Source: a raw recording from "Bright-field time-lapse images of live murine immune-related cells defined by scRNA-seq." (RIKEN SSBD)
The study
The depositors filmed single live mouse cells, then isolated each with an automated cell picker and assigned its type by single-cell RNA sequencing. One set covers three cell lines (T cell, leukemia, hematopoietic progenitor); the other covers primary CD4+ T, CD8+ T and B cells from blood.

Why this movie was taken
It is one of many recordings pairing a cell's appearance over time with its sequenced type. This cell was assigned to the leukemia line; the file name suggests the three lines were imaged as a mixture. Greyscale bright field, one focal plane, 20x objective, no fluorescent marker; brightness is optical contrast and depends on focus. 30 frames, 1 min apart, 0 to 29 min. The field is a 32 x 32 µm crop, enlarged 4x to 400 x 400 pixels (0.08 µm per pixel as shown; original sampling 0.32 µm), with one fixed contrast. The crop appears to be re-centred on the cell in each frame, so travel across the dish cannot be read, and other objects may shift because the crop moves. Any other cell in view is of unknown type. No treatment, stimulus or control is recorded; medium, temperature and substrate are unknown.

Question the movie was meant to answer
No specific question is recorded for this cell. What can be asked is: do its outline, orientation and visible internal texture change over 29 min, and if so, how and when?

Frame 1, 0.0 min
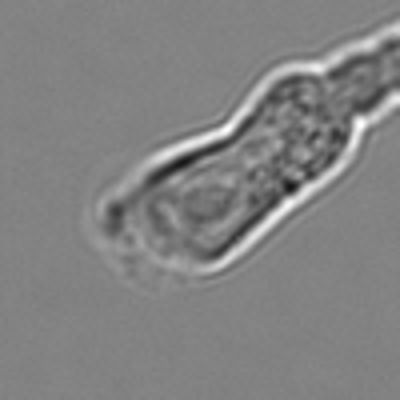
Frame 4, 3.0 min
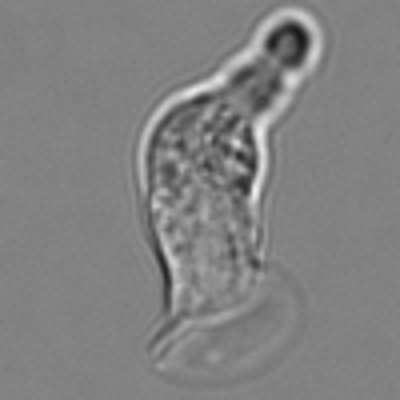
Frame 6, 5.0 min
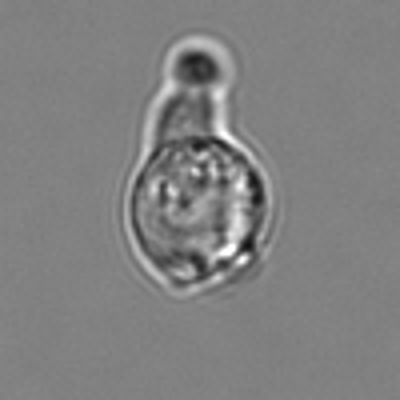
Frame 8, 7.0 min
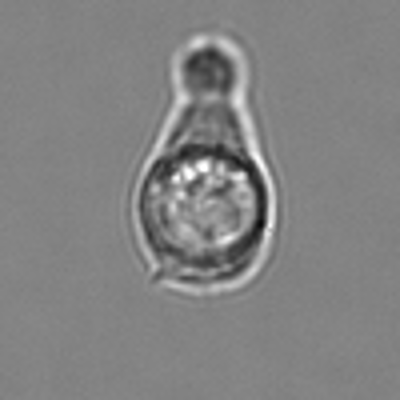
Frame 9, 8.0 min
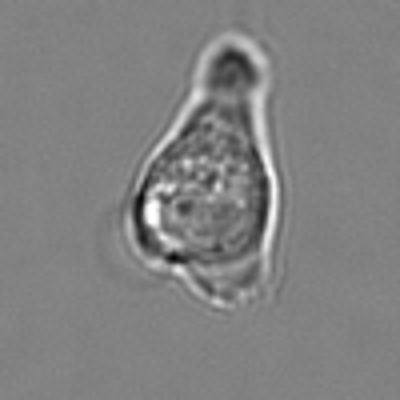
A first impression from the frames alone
Motile, uropod-bearing form is discordant with other recordings assigned to the same leukemia line. Seen: this cell averages about 5 µm per minute and keeps a knobbed tail throughout, whereas three other leukemia-line recordings noted for comparison were mostly round, one motionless and two slower, without a lasting uropod. Established: polarised 'hand-mirror' forms with a uropod are described in lymphoid leukemias, and T cells commonly form uropods. Inference: this is either real heterogeneity within the line, such as a motile state, or a mismatch between filmed and picked cell in a mixture. A fast cell can travel well over its own length between filming and picking, so pairing deserves checking.

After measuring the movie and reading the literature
One leukemia cell travels while siblings mostly stay round
One of four filmed mouse leukemia-line cells kept a knobbed tail and moved about 5 micrometres a minute for half an hour; two siblings moved or stretched only for short spells and one was still, which looks like ordinary variation, although a mix-up of cells cannot be ruled out from the films.

What cannot be settled comes first. Whether this film belongs to the sequenced leukemia cell needs its transcriptome, the pick image and progenitor-line films; none is available. The statistical test that the knob is at the rear came out against: p = 0.20 and 0.23.

White blood cells on the move usually have an advancing front and a knobbed tail, the uropod. The first reader saw this form throughout one leukemia-line film and found it at odds with three mostly round siblings. The observation holds. The crop follows the cell, but a fixed background pattern gives its true travel: mean 5.3 µm/min and 87 µm net, or 82 µm net without the clipped first frame. Body-centre tracking gives 5.5. The static cell plate15_95 reads 0.09, so neither re-centring nor enlargement creates the motion. The cell was elongated in 28 of 30 frames. A knob is visible in frames 2-30, and 21 of 28 body-centre steps led away from it.

The count is 1 of 4 leukemia cells for a lasting tail with sustained travel, and 0 of 2 T-line cells. Yet the discordance is one of degree. The siblings averaged 3.5, 1.6 and 0.09 µm/min. plate1_91, round for most of the film, stretched to nearly 2:1 and took its two fastest steps at the end. This shows that one sibling can become elongated and fast within minutes.

Evidence against that reading is real. In plate1_91, 5 of 6 protruding frames were followed by a step towards the protrusion, so these are fronts, not tails. plate8_80 took 5 of its 6 fast steps without a strong protrusion and may have drifted or rolled. The good support from siblings is therefore one cell and two steps.

The T-line films do not help the mismatch idea: both opened cells were round and near 0.5 µm/min, though two is few and two were unopened. A progenitor cell is the more serious alternative, since human progenitors form uropods when migrating.

The record does not discuss motility, and the source paper was not found. The nearest work opened, PMC7010256, reports that 10-38% of human CLL cells polarise spontaneously and that polarised cells move faster. PMC9763939 reports migration differences within one human line. One motile cell in four fits that pattern, but four cells set no frequency.

Verdict: the motile, tailed form is seen and measured; ordinary heterogeneity is the likeliest explanation, inferred at about 75%; its cause, uropod identity and label accuracy are untested. What is new is one more example, in a mouse line.

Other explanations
1) Wrong cell picked, film shows a progenitor-line cell (about 12%). For: human progenitors form a leading edge and uropod when migrating (PMC7010256); 82-87 µm of travel in 29 min makes a mis-pick geometrically possible. Against: no positive evidence, and no other cell is seen in the crop. Untestable here.
2) Wrong cell picked, film shows a T-line cell (about 4%). For: T cells commonly form uropods (established knowledge). Against: 0 of 2 T-line films shows it, both round and about 0.5 µm/min; two more T films unopened, so 2 cells only.
3) Distinct stable motile subclone of the line (about 7%). For: 1 of 4 shows a lasting tail; subclones with different migration exist in a human line (PMC9763939). Against: intermediate siblings.
4) Processing artefact (about 2%). Enlargement and re-centring cannot make a neck, knob or front; registration gives 0.09 µm/min on the static cell and consistent shifts over lags 1-3. The crop does clip frame 1 and hides neighbours. A single focal plane changes apparent texture and area (frame 18), so texture is not used. Passive drift of the main cell is not formally excluded, but shape, fibres and mostly rear knob argue against it.
Separately, the knob could be attached debris or a bleb instead of a uropod; a cytoplasmic neck argues against, no marker proves it.

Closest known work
Nearest: PMC7010256 (passages opened). Human primary CLL cells; 10-38% polarise spontaneously, with front and uropod, and polarised cells move faster and farther than round ones. Same: a mixture of round and polarised cells, the polarised being the motile ones. Differs: human, primary, CLL, 3 h films.
PMC9763939 (passages opened). Human B-leukemia and lymphoma lines in confinement: MEC-1 has pronounced uropods; HG-3 varies in shape and holds subpopulations, of which two sorted ones differed in migration; MAVER-1 and MINO rarely polarise and oscillate in place. Same: heterogeneity within a line; plate1_91 resembles the oscillating kind. Differs: human, confined.
PMC11081631 (passages opened): picking method, human retinal cells, no motility.
Not opened, abstracts only: PMC7349263, PMC2794375, PMC3619129.
Left as new: only one more example, in an unnamed mouse line.

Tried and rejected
Speed from position in the crop: rejected, the crop follows the cell; replaced by background registration.
First registration pass: peak scores of only 5.8-7.4 at three main-movie steps, so redone with a wider window, clipping and lag consistency.
Centroid bias from growing protrusions and the clipped first frame: tested with body-centre tracking and without frame 1; speeds and order of cells unchanged.
Knob at the rear as a statistical claim: failed both times against shuffles (p 0.20 and 0.23); kept only as a count.
'Siblings' protrusions all lead': narrowed, 5 of 6 in plate1_91 but 1 of 2 in plate8_80.
plate8_80 as a second crawling cell: downgraded, 5 of 6 fast steps lack a strong protrusion.
Cell size as an identity test: rejected, outlines include the halo and leukemia and T medians overlap.

